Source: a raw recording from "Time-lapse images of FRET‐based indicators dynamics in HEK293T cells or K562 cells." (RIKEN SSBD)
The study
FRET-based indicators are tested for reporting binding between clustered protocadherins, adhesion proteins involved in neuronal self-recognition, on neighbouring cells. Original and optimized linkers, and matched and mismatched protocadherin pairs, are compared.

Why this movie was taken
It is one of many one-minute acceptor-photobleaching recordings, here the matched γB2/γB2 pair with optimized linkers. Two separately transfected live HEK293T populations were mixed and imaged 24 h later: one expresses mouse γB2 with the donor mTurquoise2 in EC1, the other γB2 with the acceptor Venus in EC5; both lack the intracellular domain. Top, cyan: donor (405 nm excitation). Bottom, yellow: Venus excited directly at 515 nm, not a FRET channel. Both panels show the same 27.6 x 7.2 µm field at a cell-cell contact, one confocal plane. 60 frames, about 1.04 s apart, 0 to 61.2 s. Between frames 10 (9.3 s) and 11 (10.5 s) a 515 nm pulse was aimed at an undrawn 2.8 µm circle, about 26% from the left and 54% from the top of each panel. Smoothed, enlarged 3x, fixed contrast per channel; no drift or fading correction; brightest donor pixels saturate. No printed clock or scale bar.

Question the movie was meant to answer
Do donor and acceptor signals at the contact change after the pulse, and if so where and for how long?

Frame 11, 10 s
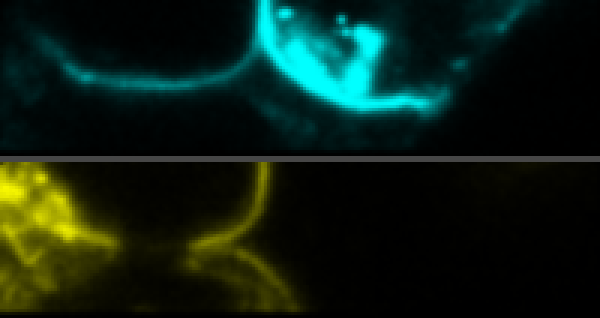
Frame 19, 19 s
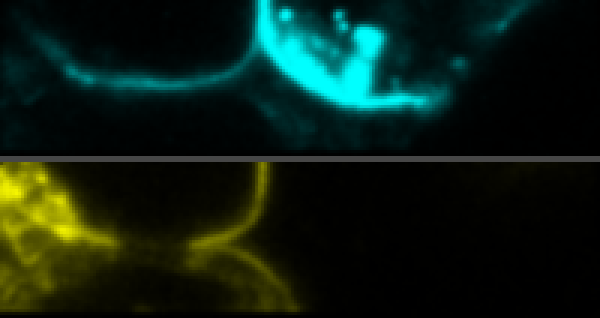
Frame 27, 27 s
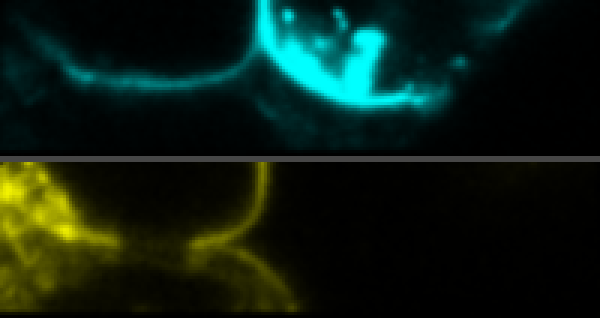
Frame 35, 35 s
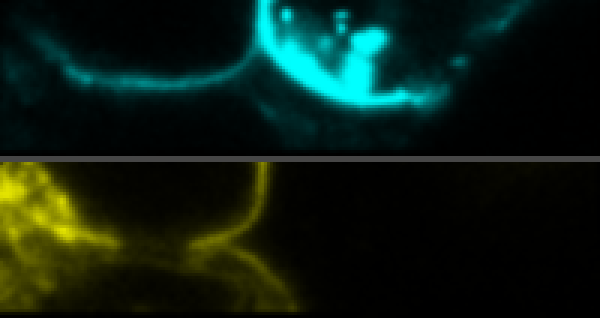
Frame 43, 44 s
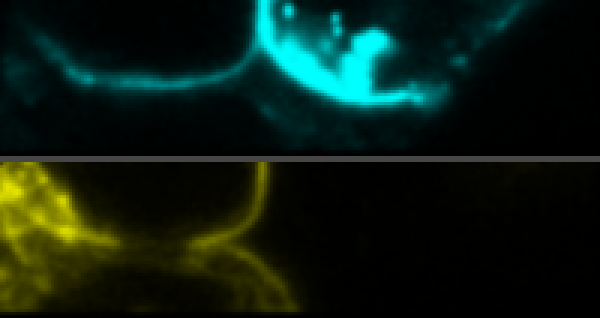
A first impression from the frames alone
Junctional Venus-γB2 without its intracellular domain is almost immobile for 51 s. Seen: the Venus gap keeps its width and both ends from 10 to 61 s, while weaker Venus just below it partly returns. Known: freely diffusing membrane proteins usually blur a gap of this size within seconds to tens of seconds. Inference: some restraint that does not need γB2's own cytoplasmic tail holds most of the pool. A trans/cis ectodomain lattice is the most interesting candidate. Crowding, a membrane dead end or a partner protein would look the same.

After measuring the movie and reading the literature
Tailless protocadherin barely moves within cell contacts
After a stretch of glowing adhesion protein at a cell-cell contact was bleached, almost no unbleached protein moved in for 50 seconds in any of six movies, although this protein lacks the inner tail that could tie it to the cell's interior; what holds it was not tested.

The tests that would name the cause (mismatched pairs, bare membrane, binding-dead γB2, a lipid-anchored marker) do not exist in this dataset. What follows is a solid measurement with an inferred mechanism.

In all six matched γB2/γB2 movies, Venus-γB2 without its intracellular domain hardly moves along the cell contact for 50 s. In the main movie the pulse cut a gap of about 3.5 µm. At the end it was about 3.3 µm, its ends nearly as sharp, and the core had regained 8% of what was lost after fading correction. The fitted diffusion is about 0.001 µm²/s. Synthetic gaps blurred at 0.003, 0.01 or 0.05 were read back correctly, so free diffusion would have been noticed. The other five recover -2 to 8%; a wider band gives 1 to 9%, and 13% in the main movie. "Almost immobile" is fair; "immobile" is not. One movie blurs measurably (0.0034), and leaving out the fading correction raises the fits to 0.003-0.010. Smoothing and averaging would soften the edges, not keep them sharp; clipping near the gap is at most 2%.

Venus just off the contact partly returns (29%; 10 to 83% in three other movies). It is probably largely internal, so it proves the assay sees recovery but is no control for plasma membrane.

What holds the protein? Not its own tail, which is absent. Donor brightens in the gap in six of six movies, so some bleached acceptors faced donors. The gain lasts in five and partly decays in one. Ectodomain binding across the contact is the simplest reading (0.65). An ordered lattice is about half of that. In its favour, tailless γB4 forms an ordered zigzag at HEK293T contacts. Against it, tailless E-cadherin, which also keeps its ectodomain sites, is only about 30% immobile. Crowding, corrals, light-induced cross-linking and a partner protein stay open.

How new? Very slow cadherin movement at HEK293 junctions is known: Cdh23, 0.0006 µm²/s, by the same kind of line profile. The source paper, PMC8593154, bleached these contacts to compute FRET efficiency. Its Fig. 2d plots Venus over time, by caption, so the missing recovery is probably on the page, but mobility is not discussed in what I read. I found no FRAP of a clustered protocadherin in open-access searches, which do not cover everything. What is left as new is a mobility value for one tailless clustered protocadherin. The next step is the same bleach on mismatched γB2/γB2γA3 contacts, which the project describes, and on cis- and trans-dead γB2.

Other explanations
1) Trans binding without an ordered lattice: fits everything equally; 0.30. 2) Crowding in a narrow overexpressed contact, or actin corrals: untested; non-binding markers in E-cadherin junctions have 26-31% immobile fraction, lower than here but in other cells; 0.15. 3) Light-induced cross-linking by the 100% pulse, or slow movement from an unstated imaging temperature (Methods passage gives none): untested; bright spots on unbleached contact look stationary in kymographs, which is weak because they may be folds; 0.10. 4) Partner protein in cis: untested; 0.05. 5) Membrane dead end: unbleached contact flanks both sides of the gap in 4 of 6 movies and the edges hardly blur; 0.03. 6) Processing artefact: 0.02. Gaussian smoothing and 3-5 frame averaging blur edges and would hide sharpness rather than create it; single frames show the gap. Fading correction matters for D but recovery stays at or below 8% raw. Display clipping near the gap is 0% in five movies and 2% in one. The clean fixed path loses one moving contact (190214_02, 1.3 px sideways); the wider band still gives 1% recovery.

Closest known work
Nearest in measurement: PMC10024700 (opened), Cdh23-eGFP at HEK293 junctions, FRAP line profiles, D = 0.0006 µm²/s. Same: method, cell family, nearly the same value. Differs: another cadherin, not described as tailless, called fluid clusters. Nearest in biology: PMC11830823 (opened), γB4 without intracellular domain forms an ordered zigzag at HEK293T contacts. Same: γB protocadherin, tail removed. Differs: fixed EM, no mobility in the passages read. PMC4728362 (opened): E-cadherin FRAP, about 59% immobile wild type, about 30% without tail; opposite outcome for a tailless cadherin. PMC8901172 (opened): zipper-lattice model, γB2 KD; no FRAP match. PMC3847041 and PMC10544333 (opened): no match for FRAP words. Left as new: the lateral mobility value for a tailless clustered protocadherin at live contacts. Not opened, cited by the source: Fernandez-Monreal 2009 on the γ-protocadherin cytoplasmic domain.

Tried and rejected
Free-membrane control: the only candidate arc (190214_01) is too faint (grey 24-49) and partly over cytoplasm. Linker effect: one original-linker movie blurs more (D 0.0034), the other does not (0.0004); not claimed. Off-contact pools as a membrane control: rejected, probably mostly intracellular, recovery 10, 24, 29 and 83%. Donor persistence as proof of donor immobility: rejected, donors facing bleached acceptors stay bright even if they exchange. The earlier reading that donor gain was lost in two movies: corrected, in 190214_02 it was sideways contact movement.

